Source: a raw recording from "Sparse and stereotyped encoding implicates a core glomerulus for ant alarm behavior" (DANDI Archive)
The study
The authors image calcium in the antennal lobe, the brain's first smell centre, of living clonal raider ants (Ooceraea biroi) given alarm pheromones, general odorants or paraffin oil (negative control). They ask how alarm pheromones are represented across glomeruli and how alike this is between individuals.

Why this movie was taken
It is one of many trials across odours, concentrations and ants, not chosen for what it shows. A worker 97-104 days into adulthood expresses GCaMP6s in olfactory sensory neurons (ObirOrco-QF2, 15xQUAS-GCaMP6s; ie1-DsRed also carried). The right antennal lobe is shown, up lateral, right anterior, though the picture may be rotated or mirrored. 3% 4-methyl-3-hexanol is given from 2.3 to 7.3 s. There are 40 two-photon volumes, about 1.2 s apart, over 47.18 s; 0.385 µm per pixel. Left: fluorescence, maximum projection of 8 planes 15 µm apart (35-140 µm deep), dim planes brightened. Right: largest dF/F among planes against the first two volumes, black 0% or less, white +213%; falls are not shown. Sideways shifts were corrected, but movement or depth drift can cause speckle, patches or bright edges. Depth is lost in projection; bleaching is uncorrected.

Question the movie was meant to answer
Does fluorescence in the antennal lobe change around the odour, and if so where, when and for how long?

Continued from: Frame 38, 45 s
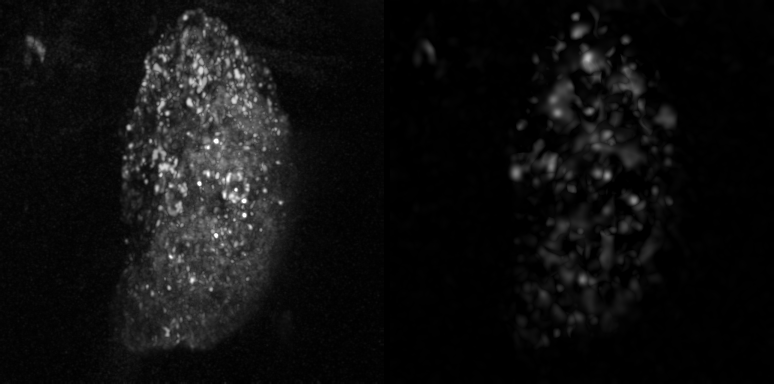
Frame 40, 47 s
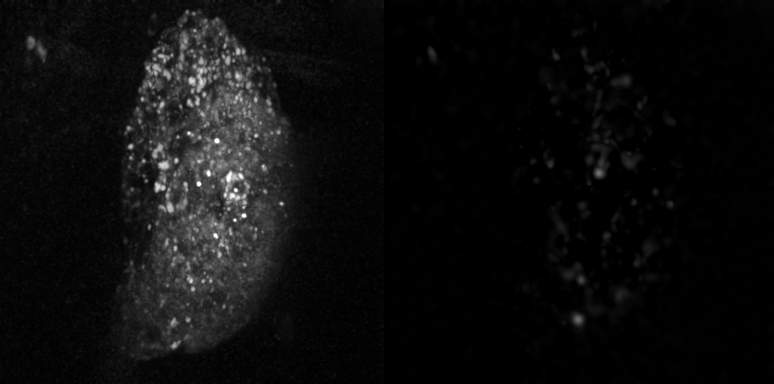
The third responder's sensory axons probably still hold slightly raised calcium almost 40 s after the valve closed, while the main pair are at or near rest. The lobe stays displaced at 46 s, then within one volume probably returns near its baseline depth: flecks and broad tip patches collapse together and the older resting ring regains its outline. The third responder's companion spot vanishes with them, leaving its original spot with a short arm. That spot is about a third dimmer than at 33 s, but a little brighter than in the quiet volume at 44 s, so its recovery is incomplete and its exact level depends on the slice. The rounded glomerulus has lost even the faint hook seen at 44 s, and the second leaves no distinct trace.

A small far-end spot appears at 46 s and persists, but it arose during displacement, so a late response is doubtful.

Overall, this trial supports a sparse response: two strong glomeruli, a slower third group between them and a weaker, shorter-lived group at the far end, with other weak candidates. They recover at different rates. Whether slow recovery reflects lingering odour, firing or calcium clearance remains open.

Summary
Olfactory sensory axons bring odour signals from the antenna into antennal lobe glomeruli. Orco-driven GCaMP6s should report calcium in these axons, not in their target neurons. The lobe begins quiet, then probably shifts in depth as the valve opens near 2 s, scattering flecks across the map. From about 6 s, with 4-methyl-3-hexanol on, sensory axons in a rounded glomerulus take up calcium. A second group and a weaker far-end group join by 7 s, and a patch between the main pair strengthens slowly from 8 s to about 20 s. At 8 s the first glomerulus is visible as a new ring in the fluorescence itself. The main pair peak near 10 s, soon after the valve closed at 7.3 s. The second and far-end groups fall below half of their peaks by about 21 s and the rounded one to about half by 24 s, fading to a faint hook at 44 s; a remnant of the patch between them persists at 47 s. Repeated depth shifts, as at 30 s, interrupt the record.

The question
Yes for the strongest changes. Fluorescence rises in two glomeruli, more weakly at the far end, and slowly in a third group between the main pair, while most of the lobe shows no convincing response. A cluster near the far end and a brief patch on the opposite margin are weaker candidates. The 0 s and 8 s frames show the onset, 24 s the persistence and 47 s the recovery; 30 s shows how displacement mimics widespread activity. The increases last roughly 20 s at the far end, 25 s in the second group, 35 to 40 s in the rounded one, and at least 39 s in the third. In another trial of this ant with the same odour, the rounded, second and far-end groups and the nearby cluster brightened in the same places; the third had no certain counterpart. With 4-methyl-3-heptanone the rounded glomerulus and the opposite margin responded, but the second and far-end groups did not, so the pattern depends on the odour. Other work also finds that only a few of about 500 glomeruli answer alarm pheromones (PMC11265976). Depth shifts, and a lobe about a tenth dimmer by the end, make durations approximate. Inhibition cannot be seen, and no paraffin oil trial was compared.

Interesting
1. Calcium outlasts the pulse by tens of seconds, and the last group to rise recovers last. Receptor kinetics, sustained firing or calcium clearance may differ between axon groups. I am sure of persistence, fairly sure that the second recovers before the rounded one, and less sure of the third, because displaced tissue lies beside it. Motion-corrected repeats, antennal recordings and measurement of odour clearance with a photoionisation detector would help.

2. The rounded glomerulus answers both alarm odours, the second only this alcohol. They could be the broad and alcohol-tuned "panic glomeruli" described in this species, the latter silent to 4-methyl-3-heptanone (PMC11265976). This is a guess from tuning alone. Mapping both to reference anatomy, with 4-methyl-3-heptanol trials, would test it.

3. The rounded glomerulus brightens mainly in its rim, around a dim centre (8 and 24 s). Sensory terminals may occupy its outer layer, leaving the core to other neurites. I am moderately sure, because the rim returns after shifts, although uneven baseline could contribute. High-resolution stacks with synaptic and projection-neuron labels would test this.

4. The first large depth shift coincides with valve opening, and flecks also appeared in that volume in the two other trials of this ant that were compared. It could be a muscular reaction to odour or air, but similar shifts recur irregularly, so confidence is low. Filming the body during odour, paraffin oil and no-air trials would show whether shifts follow the stimulus.

